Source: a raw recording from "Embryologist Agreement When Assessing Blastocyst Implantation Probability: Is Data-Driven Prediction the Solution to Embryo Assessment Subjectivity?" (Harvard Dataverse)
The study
Embryologists and a model graded time-lapse videos of human IVF embryos for implantation probability, and three embryologists gave Gardner scores. There are no treatment or control groups. This embryo's grades and outcome are not given.

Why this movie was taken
It is one recording of many, collected for grading and not chosen for any particular event, so it may be uneventful. It follows one living embryo in a round microwell of a time-lapse incubator (EmbryoScope-type, inferred). Grey is label-free transmitted light at one focal plane, with no fluorescent marker; the large ring is the well wall. There are 473 frames about 15 min apart, from 0.9 to 118.8 h on the instrument's clock (zero inferred to be insemination); frame 100 = 25.6 h, 200 = 50.6 h, 300 = 75.6 h, 400 = 100.6 h. Pixel size, insemination method and culture conditions are unknown; no stimulus is recorded. The 706 source frames were resampled to even steps, a final part without an embryo was cut, and corner labels were blanked. The compressed video was shrunk to 360 px, with fixed contrast and no registration; abrupt whole-field changes in position, focus or brightness are probably instrumental.

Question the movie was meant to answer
How does this embryo change in form over the recording, and when, as a basis for grading?

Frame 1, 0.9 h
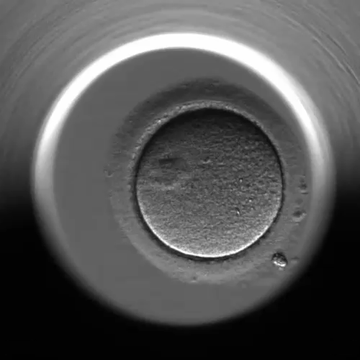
The system is a single human egg at the start of development, enclosed in its zona pellucida, the thick glycoprotein coat seen as a broad, faint shell. In a fertilized human egg, sperm-delivered PLCζ normally sets off calcium oscillations that release cortical granules and let meiosis II finish. A second polar body is then extruded, two pronuclei form and meet, and the first cleavage follows about a day after insemination. Stored maternal products run the early cleavages until the embryonic genome takes over, mainly around the 4- to 8-cell stage. Compaction, cavity formation and separation of inner cell mass from trophectoderm come later. The recording tests whether, and when, this embryo passes those steps.

At 0.9 h the egg is still one round cell that nearly fills the zona, leaving little perivitelline space. Its cytoplasm is finely granular, with a few small refractile inclusions and one smoother patch toward one side, perhaps an organelle-poor region or a mark left by injection. No pronuclei are visible, as expected this early, and no polar body is clear in this plane. The cumulus is already gone apart from a few remnants on the zona, which suggests ICSI, though the method is unrecorded. Fertilization itself cannot yet be confirmed.

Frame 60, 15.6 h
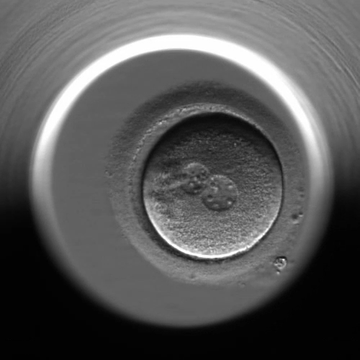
The egg has been fertilized and is now a two-pronucleate zygote, so meiosis has evidently finished and both parental genomes have been packaged into nuclei. Neither pronucleus is visible at 5.9 h, but both lie near the cell centre by 8.4 h. They then enlarge and meet by about 13 h, probably as chromatin decondenses, nuclear import swells them, and dynein draws them together along microtubules of the sperm aster. Each contains several scattered nucleolar precursor bodies, not yet lined up along the contact. DNA replication is probably under way but cannot be seen.

A second blurred patch joins the first between 3.4 and 5.9 h. This suggests that the "organelle-poor region" noted earlier was really the first polar body out of focus, and the newcomer the second. If so, the smaller pronucleus beside them is probably maternal and the larger paternal. The zygote has also shrunk slightly, widening the perivitelline space, as is common after activation.

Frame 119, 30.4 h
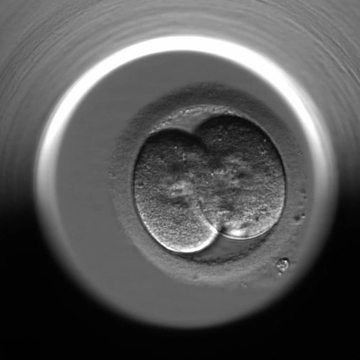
The zygote has completed its first mitosis and is now a two-cell embryo. At 20.4 h the two pronuclei are still intact side by side, with some nucleolar precursor bodies having gathered near their contact. By 20.6 h both have vanished, leaving only a vague patch, so their envelopes have broken down. That loss of both within about 15 minutes fits cell-wide CDK1 activation, which would also condense the chromosomes. In other human zygotes, the parental chromosomes then assemble on a shared or initially dual spindle, which cannot be seen here.

By 22.9-23.1 h the cell is undivided but longer along the coming division axis and flattened across it, perhaps from anaphase elongation. By 23.4 h a cleft separates two blastomeres, presumably cut by an actomyosin ring between the chromosome sets; cytokinesis therefore takes no more than about 15-30 minutes. The daughters then change shape and slide against each other for one to two hours, probably from lingering cortical contractility, while central mottling returns to both. They look similar in size, with no obvious fragmentation. Through 30.4 h they settle into rounder shapes and stay uncleaved, probably in their second cell cycle. Their nuclei cannot be resolved among the mottled patches, so normal chromosome segregation cannot be judged.

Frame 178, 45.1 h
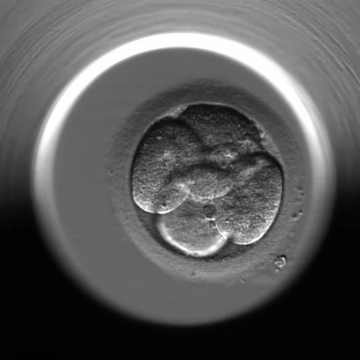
Both blastomeres have completed the second cleavage, and the embryo is now at the four-cell stage. By 34.4 h the central mottling has faded in one blastomere but persists in its sister, which clears only about an hour later. This probably reflects entry into mitosis, as nuclear envelopes break down and organelles redistribute, so one cell is slightly ahead. That cell divides first, at about 35.9 h, giving three cells; its sister follows by 36.4 h. The three-cell stage thus lasts only about half an hour, and the sisters' cycles were fairly synchronous.

The cells overlap in depth, with one below focus, which suggests a roughly tetrahedral packing. In human embryos this usually arises when the two spindles lie crosswise, and it increases contact between cells. The clefts sharpen by 40.1 h, then all four stay undivided through 45.1 h, presumably in their third cycle.

Small blebs appear along the newest cleft during the second of these divisions and persist at the junctions, and a rounded body becomes clear centrally by 45.1 h. They are probably minor cytoplasmic fragments, although the larger could be a displaced polar body.

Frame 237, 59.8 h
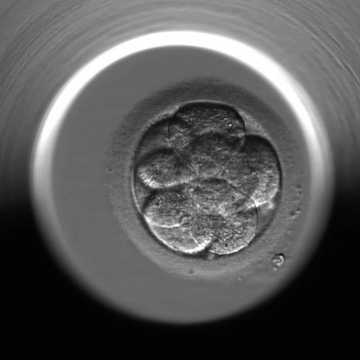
The embryo has gone through its third round of cleavage and now has about eight blastomeres, though overlap in depth prevents an exact count. All four cells are still undivided at 47.6 h. By 49.4-50.1 h the central mottling has faded and the cytoplasm looks even, most clearly in the flank cell, the same change that preceded the second cleavage, so it was probably entering mitosis.

By 50.6 h smaller daughters have replaced that flank cell, and further small cells appear by about 52.1 h, while the large cell opposite is still whole. That last large cell divides between 53.6 and 53.9 h. A gap then opens under the zona on its side, and by 54.9 h its daughters have a ruffled, blebbing margin, perhaps from cortical contractility during and after cytokinesis. By 57.4 h the daughters have shifted into part of that gap, and little changes afterwards.

The visible divisions thus fall within about three and a half hours. The cells remain distinctly outlined, so compaction has not begun. Small fragments persist at the margin; the central rounded body is no longer visible, perhaps displaced or resorbed. Genome activation is expected about now but cannot be seen.

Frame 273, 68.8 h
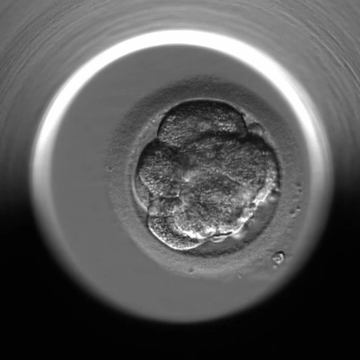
The embryo has begun to compact, early for a human embryo, but only part of it joins in. At 61.3 h the blastomeres are still distinctly outlined. From 62.8 h their clefts grow shallow, and by 65.8 h most boundaries have blurred as the cells pull into a broad mass, opening space under the zona on one side. In other human embryos, this comes mainly from rising actomyosin tension at the free cell surfaces, with E-cadherin holding the contacts; neither is visible here.

By 67.3 h one flank cell has rounded away from the mass, with a smaller body and another cell beside it. By 68.8 h that flank cell presses back, while a domed cell at the opposite end of that flank is sharply outlined again. The adhesion is therefore still reversible, perhaps because some cells are rounding for mitosis, though no division is clear. Weak contractility or abnormal chromosomes could also explain incomplete joining. Small fragments remain outside, along the mass's free edge.

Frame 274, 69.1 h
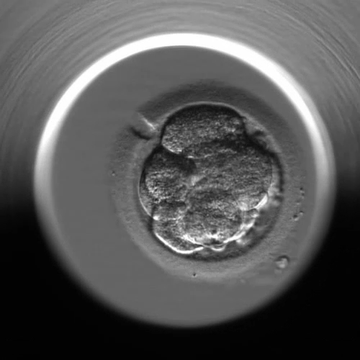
The embryo's zona pellucida has been opened, most likely by a clinician rather than by the embryo. At 68.8 h the coat is unbroken beside the notch between the domed cell and its flank neighbour. By 69.1 h a straight-sided channel crosses most or all of its thickness there. A cut this clean within about 15 minutes, with no cell pushing against it and the whole well slightly displaced, fits laser-assisted hatching on day 3, though no procedure is recorded. The laser would dissolve the glycoprotein matrix by local heating, and the gap in the notch would keep the cells clear of it.

No blastomere has visibly lysed or gone missing, which argues against biopsy. Outlines look somewhat crisper around the domed cell and along the mass's free edge, but a focus change could explain this, so I would not call it decompaction.

If the embryo forms a blastocyst, it could herniate through this opening early, before the zona has thinned much.

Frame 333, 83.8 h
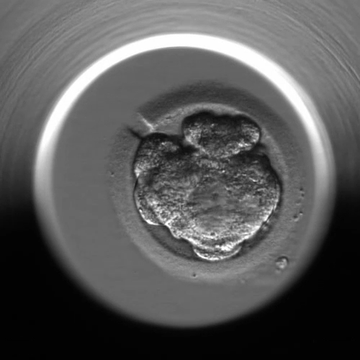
The embryo passes through a burst of cell division, completes most of its compaction, then partly loosens again. The domed cell is still whole at 69.3 h, but smaller cells have replaced it by 69.6 h, and from 70.1 h other rounded cells bulge from the mass's free edge. They are drawn back in by about 71.9 h. This favours mitotic rounding as the reason adhesion was interrupted, since a cell entering mitosis stiffens and loosens its contacts. By 74.1 h nearly all boundaries are lost in a smooth morula, with one flank cell still protruding. Rising cortical tension and cadherin adhesion probably drive this flattening, and contact-free surfaces would begin to polarize.

From 76.3 h pale, smooth-edged areas appear at the margin opposite the zona opening, and by 81.3 h the mass is broader, with an evenly textured central region. These could be stretched outer cells or early fluid pockets; no clear cavity is resolved, so I would not call this a blastocyst.

Rounded cells protrude at the margin again from 80.6 h, and at 83.1 h a two-lobed body bulges abruptly from the domed cell's former pole, separated by deep clefts by 83.8 h. It may be a dividing cell, a daughter pair or cells being excluded from the morula. A lobe now lies at the zona channel, but none has herniated.

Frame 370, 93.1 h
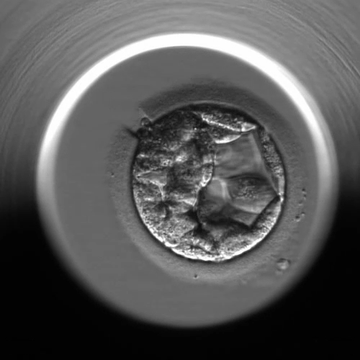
The morula becomes a blastocyst as its outer cells seal and pump fluid inward. The two-lobed body sinks back into the mass by 86.8 h, which argues against my earlier suggestion of exclusion. Only tiny gaps lie between cells at 85.3-86.8 h, but by 88.3-90.1 h many angular pockets and sharp boundaries open between them. By 91.6 h one large cavity occupies the side away from the zona opening, and by 93.1 h it spans about half the embryo.

Na+/K+-ATPase probably drives salt inward and water follows, with tight junctions preventing leakage. In mouse embryos, pressurized fluid fractures cell contacts and the small pockets drain into one lumen, which fits this sequence. The cavity's outer cells are stretched into thin plates, the emerging trophectoderm, while cells packed opposite probably include the future inner cell mass.

The swelling embryo now fills the zona. A small vesicle sits in the channel at 93.1 h, either a displaced fragment or a first herniating bleb.

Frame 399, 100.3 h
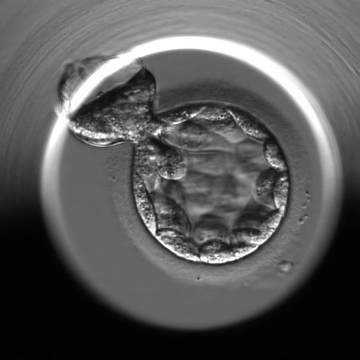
The blastocyst has begun hatching through the opened zona, after one collapse and recovery. A cellular bleb fills the channel from 93.3-93.6 h and bulges beyond it by 94.6 h, while several outer cells round up. Within the next 15 minutes the cavity largely empties, the embryo pulls away from the zona opposite, and the bleb shrinks; both are gone by 95.6 h. That retraction shows the bleb was continuous with the embryo, favouring a herniating bleb over a loose fragment in the earlier note. The outer epithelium probably leaked, perhaps at the strained bleb or where cells rounded for division, and cortical tension expelled the fluid; so fast a loss fits a breach better than slowed pumping.

From 95.9 h a cavity reopens, and by 96.8 h it is clear, so the seal and ion pumping evidently recovered. A bleb re-emerges at 97.1-97.3 h and is a hollow, thin-walled hernia by 97.6 h. It reaches the well wall by about 98.1 h and spreads over it by 100.3 h, while the zona remains thick. Fluid pressure is probably escaping through the weak point instead of stretching the coat.

Trophectoderm cells now dome inward around a larger cavity. The cluster beside the channel, possibly inner cell mass, shrinks from 98.6 h as dense granular material fills the base of the hernia; some of its cells are probably entering the hernia, but their identity is uncertain.

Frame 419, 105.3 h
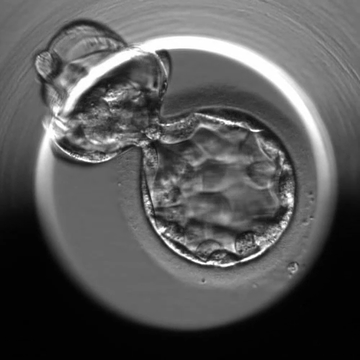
Hatching continues without another collapse, and the blastocyst is becoming a dumbbell pinched at the zona channel. The cavity inside the zona stays open while the hernia swells further over the well wall, so ion pumping and the epithelial seal are probably holding, with fluid perhaps shared through the neck. A clear space widens between the hernia's granular contents and its thin outer layer from 102.8 h, suggesting trophectoderm stretched around fluid. The embryo within its zona also shifts away from the hernia relative to the well, probably because the growing hernia pushes against the wall.

The lobed cells beside the channel become a strand at 101.1 h, bunch at its inner mouth by 102.8-103.6 h, and leave only a small cluster in the neck by 105.3 h. Some have probably been squeezed outward, so the dense material outside could include inner cell mass, although granular cells also remain inside. Many trophectoderm cells around the zona-bound cavity flatten, consistent with stretching. The zona remains thick, so its channel still limits escape.

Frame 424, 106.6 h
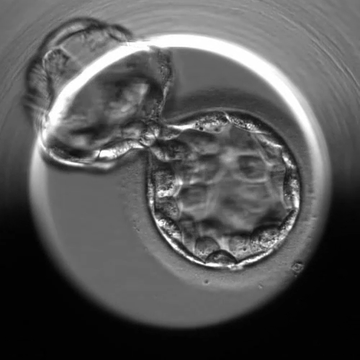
Hatching continues, with the hernia still swelling while the trophectoderm left inside the zona relaxes a little. The hernia bulges farther over and along the well wall, and the zona-bound part is displaced farther from it relative to the well. From 105.8 h, cells lining the inner cavity near the channel thicken and dome inward, and by 106.6 h much of the rim looks thicker. Fluid has probably shifted through the neck, easing stretch on the inner epithelium, although local rounding for division or contraction is possible. The inner cavity stays open and its cells stay against the zona, so this is not another collapse.

At the neck, one rounded cell is joined by several bunched cells by 106.6 h, probably held up by the stiff zona rim.

The hernia's granular contents give way to smooth, blurred shapes as it probably lifts out of the focal plane. The dense material is therefore still there but out of focus, and whether it is inner cell mass or trophectoderm viewed face-on cannot be settled here.

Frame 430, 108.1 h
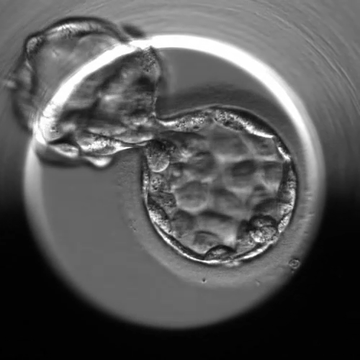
The blastocyst keeps hatching as two connected parts, and the hernia changes shape more than it simply swells. Its far end reaches farther beyond the well wall by 107.1 h, draws back slightly at 107.6 h and extends again by 108.1 h, though a focus change at 107.6 h may exaggerate the step. Its lower lining, inside the well, thickens and puckers from 106.8 h and stays so. Trophectoderm contraction, pressing on the wall, or fluid shifting toward the free end could explain this; the inner cavity stays open, so it is not a collapse.

A lens-shaped granular cell lies just outside the neck by 106.8 h, and the rounded cell in the neck fades from view over the next half hour. One of the bunched cells may have squeezed through, although the focus shift leaves this open. Another cell domes at the channel's inner mouth by 108.1 h.

On the inner wall opposite the hernia, a thickened trophectoderm cell rounds up by 107.8 h and becomes a lobed cluster by 108.1 h. This favours the division suggested earlier, although extrusion of a dying cell is possible.

The face-on trophectoderm now resolves as a polygonal sheet, partly through refocusing near 107.6 h. No distinct inner cell mass is identifiable.

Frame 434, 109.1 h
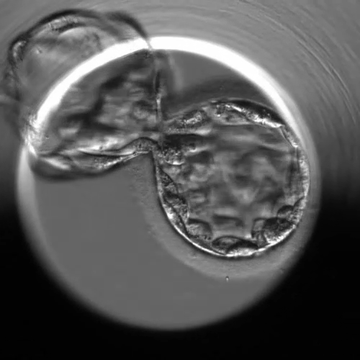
The hernia resumes filling while the zona-bound trophectoderm keeps turning over, apparently by division. The hernia reaches farther beyond the well rim, and its puckered lower lining smooths and bulges downward by 108.8-109.1 h, so the thickening noted earlier was temporary. Continued pumping, with some fluid passing through the neck, is a likely cause. As the hernia braces against the wall, the zona-bound part is pushed toward the opposite well wall with little change in size, so the inner cavity neither collapses nor clearly expands.

Opposite the channel, the lobed cluster settles by 108.3 h except for one dome, which is a smooth, round cell by 108.6 h. Two bodies separated by a cleft replace it by 108.8 h and flatten into the rim by 109.1 h. Such rounding, splitting and respreading within an hour strongly favours mitosis over extrusion, although chromosomes are not visible.

The cell at the channel's inner mouth loses its round outline among neighbours. The face-on sheet blurs, probably tilting out of focus; the inner cell mass remains unlocated.

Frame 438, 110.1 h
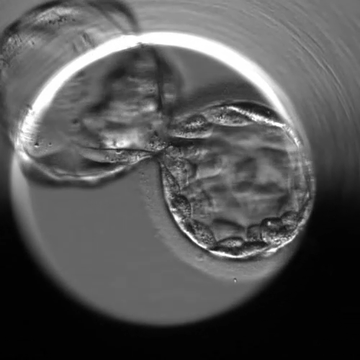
The blastocyst keeps moving its volume outward, with the hernia expanding while the zona-bound part contracts very slightly at most. The hernia extends farther past the well rim, and its lower lining bulges downward and is drawn into a longer, smoother, thinner arc by 110.1 h, as expected of trophectoderm stretched around fluid. The blurred cellular shapes inside it draw back toward the neck, widening the clear space. Ion pumping probably continues, with some fluid passing through the neck.

At the channel's outer mouth, a cell arched over the zona lip flattens by 109.6 h, and the lining then runs straight to a sharp pinch. Increasing tension in the hernia wall could explain this. Small vesicles become clear near the neck from 109.8 h; they may be fragments or droplets newly in focus.

Inside the zona, several rim cells dome more distinctly, and those opposite the channel form a lobed cluster by 110.1 h. Reduced stretch or further division is possible, but no complete split is resolved. The inner cavity stays open.

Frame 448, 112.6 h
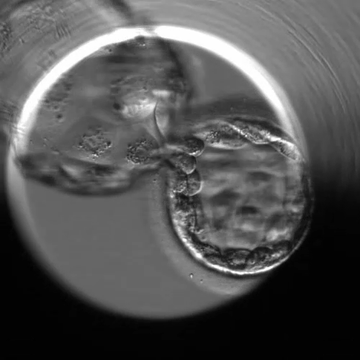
The hernia keeps expanding, and its trophectoderm is now stretched thin enough that single cells can be read face-on. Its outline continues beyond the well until much of it leaves view by 112.6 h. Near the neck, scattered granules resolve into two clusters from 110.6 h, and by 111.8-112.1 h each surrounds a smooth, round area, probably a nucleus ringed by organelles or lipid droplets in a flattened cell. Some of the "fragments or droplets" noted earlier were therefore probably perinuclear granules.

The blurred cellular material in the hernia narrows toward a body tethered to the neck by a tapering strand, clearest from 111.8 h. This suggests a fold or stretched cell under tension; the body could include inner cell mass, but it is too blurred to identify.

Inside the zona, cells at the channel's inner mouth round into a row of distinct domes by 111.3-112.6 h, probably crowded against the stiff rim or less stretched. None is seen passing through. The zona-bound part shifts farther from the hernia with its cavity still open, so hatching continues without collapse.

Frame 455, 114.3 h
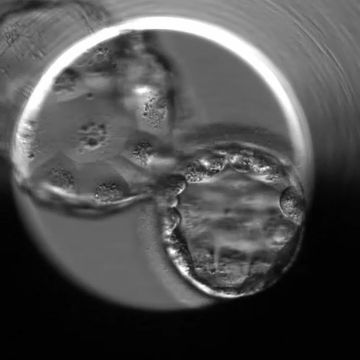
The blastocyst is still moving trophectoderm out through the zona channel, and one probable passage can now be followed. At 112.8-113.1 h a granular cell domes at the channel's inner mouth, joined to a thin curved edge reaching into the hernia. At 113.3-113.6 h its leading part is drawn out into the neck while its granular body still sits at the inner mouth, and by 113.8 h a granular centre lies outside in a flat, angular cell in the same place. Focus also shifts at that last step, so the match is likely but not certain. The tapering "strand" noted earlier was therefore probably this cell's stretched edge, not a tether to possible inner cell mass. Tension in the hernia's sheet, transmitted through cell junctions, may pull it out, aided by fluid pressure.

The hernia now shows several broad polygonal cells with central granule clusters, partly because focus changed. A domed cell on its wall flattens from 113.8 to 114.3 h, consistent with stretching.

Inside the zona, the cavity stays open. A cell opposite the channel swells inward from 113.3 h and is round by 114.3 h, probably entering mitosis. Fine threads near the cavity floor may be cytoplasmic strings or cell edges.

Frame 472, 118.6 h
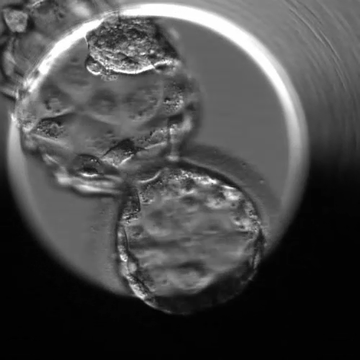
The blastocyst partly deflates, refills and then slackens again, and its probable inner cell mass is finally recognizable in the hernia. The rounded cell opposite the channel is still whole at 114.6 h; by 114.8 h two smaller round cells lie there instead, which fits a completed mitosis, though focus shifts at that step. By 115.1 h the hernia has shrunk, its lower lining puckers and the zona-bound part slides back toward it. Both compartments stay open, so this is a partial collapse, probably from a brief leak or contraction. The hernia re-expands and its trophectoderm flattens by 116.3-118.3 h, implying restored sealing and pumping. Between 118.3 and 118.6 h it narrows again, its cells crowd and its lower edge folds, probably a second, smaller deflation, although pivoting and focus may exaggerate it.

A dense, granular cell mass on the hernia's far wall is blurred through 117.1 h, textured by 117.8 h and sharp from 118.1 h. It came into focus rather than formed then; its compactness against thin trophectoderm, opposite the channel, suggests inner cell mass, with small vesicles or fragments at its edge. In mouse embryos hatching in a figure-eight, an inner cell mass carried outside likewise lies opposite the hatching site after the outer part collapses (PMC5383253). This supports the 105.3 h suggestion that inner cell mass had left the zona.

Hatching remains incomplete, with trophectoderm still inside the zona.

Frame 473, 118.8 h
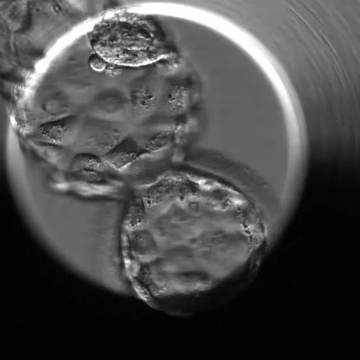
The blastocyst is still holding its fluid and hatching as the recording ends, with only small changes over this last quarter hour. The hernia is slightly broader, and the lining around the zona-bound cavity looks a little thicker, especially near the channel's inner mouth. Some fluid may have passed outward through the neck, although a focus shift could account for part of this. The slight broadening suggests that the hernia is starting to refill after narrowing by 118.6 h, though its lower edge is still folded.

The probable inner cell mass remains a dense, sharply bounded oval against the hernia's far wall. It appears slightly shallower, perhaps from tilt or stretching of the underlying trophectoderm, and the vesicle at its edge persists. Granules in one flat trophectoderm cell sharpen, probably through focus, while cells along the lower lining remain domed.

The embryo therefore ends as an expanded, actively hatching blastocyst, with trophectoderm still inside a thick zona. Its implantation potential cannot be read from form alone.

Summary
A human zygote divides on stored maternal products, then its cells adhere, polarize and build a fluid-pumping epithelium. Two pronuclei appeared by 8.4 h, met by about 13 h and vanished between 20.4 and 20.6 h. The embryo had two cells by 23.4 h, three at about 35.9 h, four by 36.4 h and about eight by 54 h. Compaction began near 62.8 h, was interrupted while cells rounded and divided until about 71 h, and peaked around 74 h, then partly loosened. Pockets opened between cells at 88-90 h and one large cavity formed by 91.6-93.1 h, probably through ion pumping and sealed junctions.

The zona was opened between 68.8 and 69.1 h, probably by laser. The blastocyst bulged into the channel from 93.3 h, collapsed between 94.6 and 95.6 h, began to reopen a cavity at 95.9 h and formed a lasting hernia from 97.6 h. Fluid and trophectoderm then moved outward, with a partial deflation near 115 h and probably a smaller one by 118.6 h. At 118.8 h it was still hatching, with trophectoderm inside a thick zona and a probable inner cell mass in the hernia.

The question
The movie answers it clearly for the main changes of form, which run from single cell (0.9 h) through two, four and about eight cells (23.4, 36.4, about 54 h), compaction (62.8-74.1 h) and cavity formation (88.3-93.1 h) to hatching (from 93.3 h). As a basis for grading it answers only partly. Overlap hides the exact cell count after four, nuclei and chromosomes are mostly unresolved, and the probable inner cell mass is sharp only from 118.1 h. The early hatching should not be scored as spontaneous, because the zona channel appeared within one interval (68.8 to 69.1 h). Implantation potential cannot be judged, since the outcome is not given.

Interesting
Compaction was early, interrupted and reversible: it began at 62.8 h, against averages of about 79-88 h in one published series (PMC9883889), cells re-rounded at 66-71 h, and the morula loosened by 83.8 h before cavitating. The reversal is fairly certain. The domed cell was replaced by smaller cells at 69.3-69.6 h, so mitotic rounding probably explains part of it, but weak contractility or aneuploidy could contribute. Live DNA and myosin imaging in donated research embryos, with single-cell sequencing, would separate these.

One trophectoderm cell appeared to pass through the channel at 112.8-113.8 h, suggesting that tension in the outer sheet pulls cells out. I am moderately sure of the passage and less sure of the cause. Membrane labelling with laser cuts to the outer sheet could test it; lowering cavity pressure would test the alternative push.

Hatching proceeded while the zona stayed thick, so the opening probably uncoupled escape from zona thinning and may have guided the inner cell mass outward. The first is likely, the second speculative. In mouse figure-eight hatching the site's distance from the inner cell mass affects how wide that mass is (PMC5383253). Openings placed near or opposite the inner cell mass, with lineage markers, could test it here.

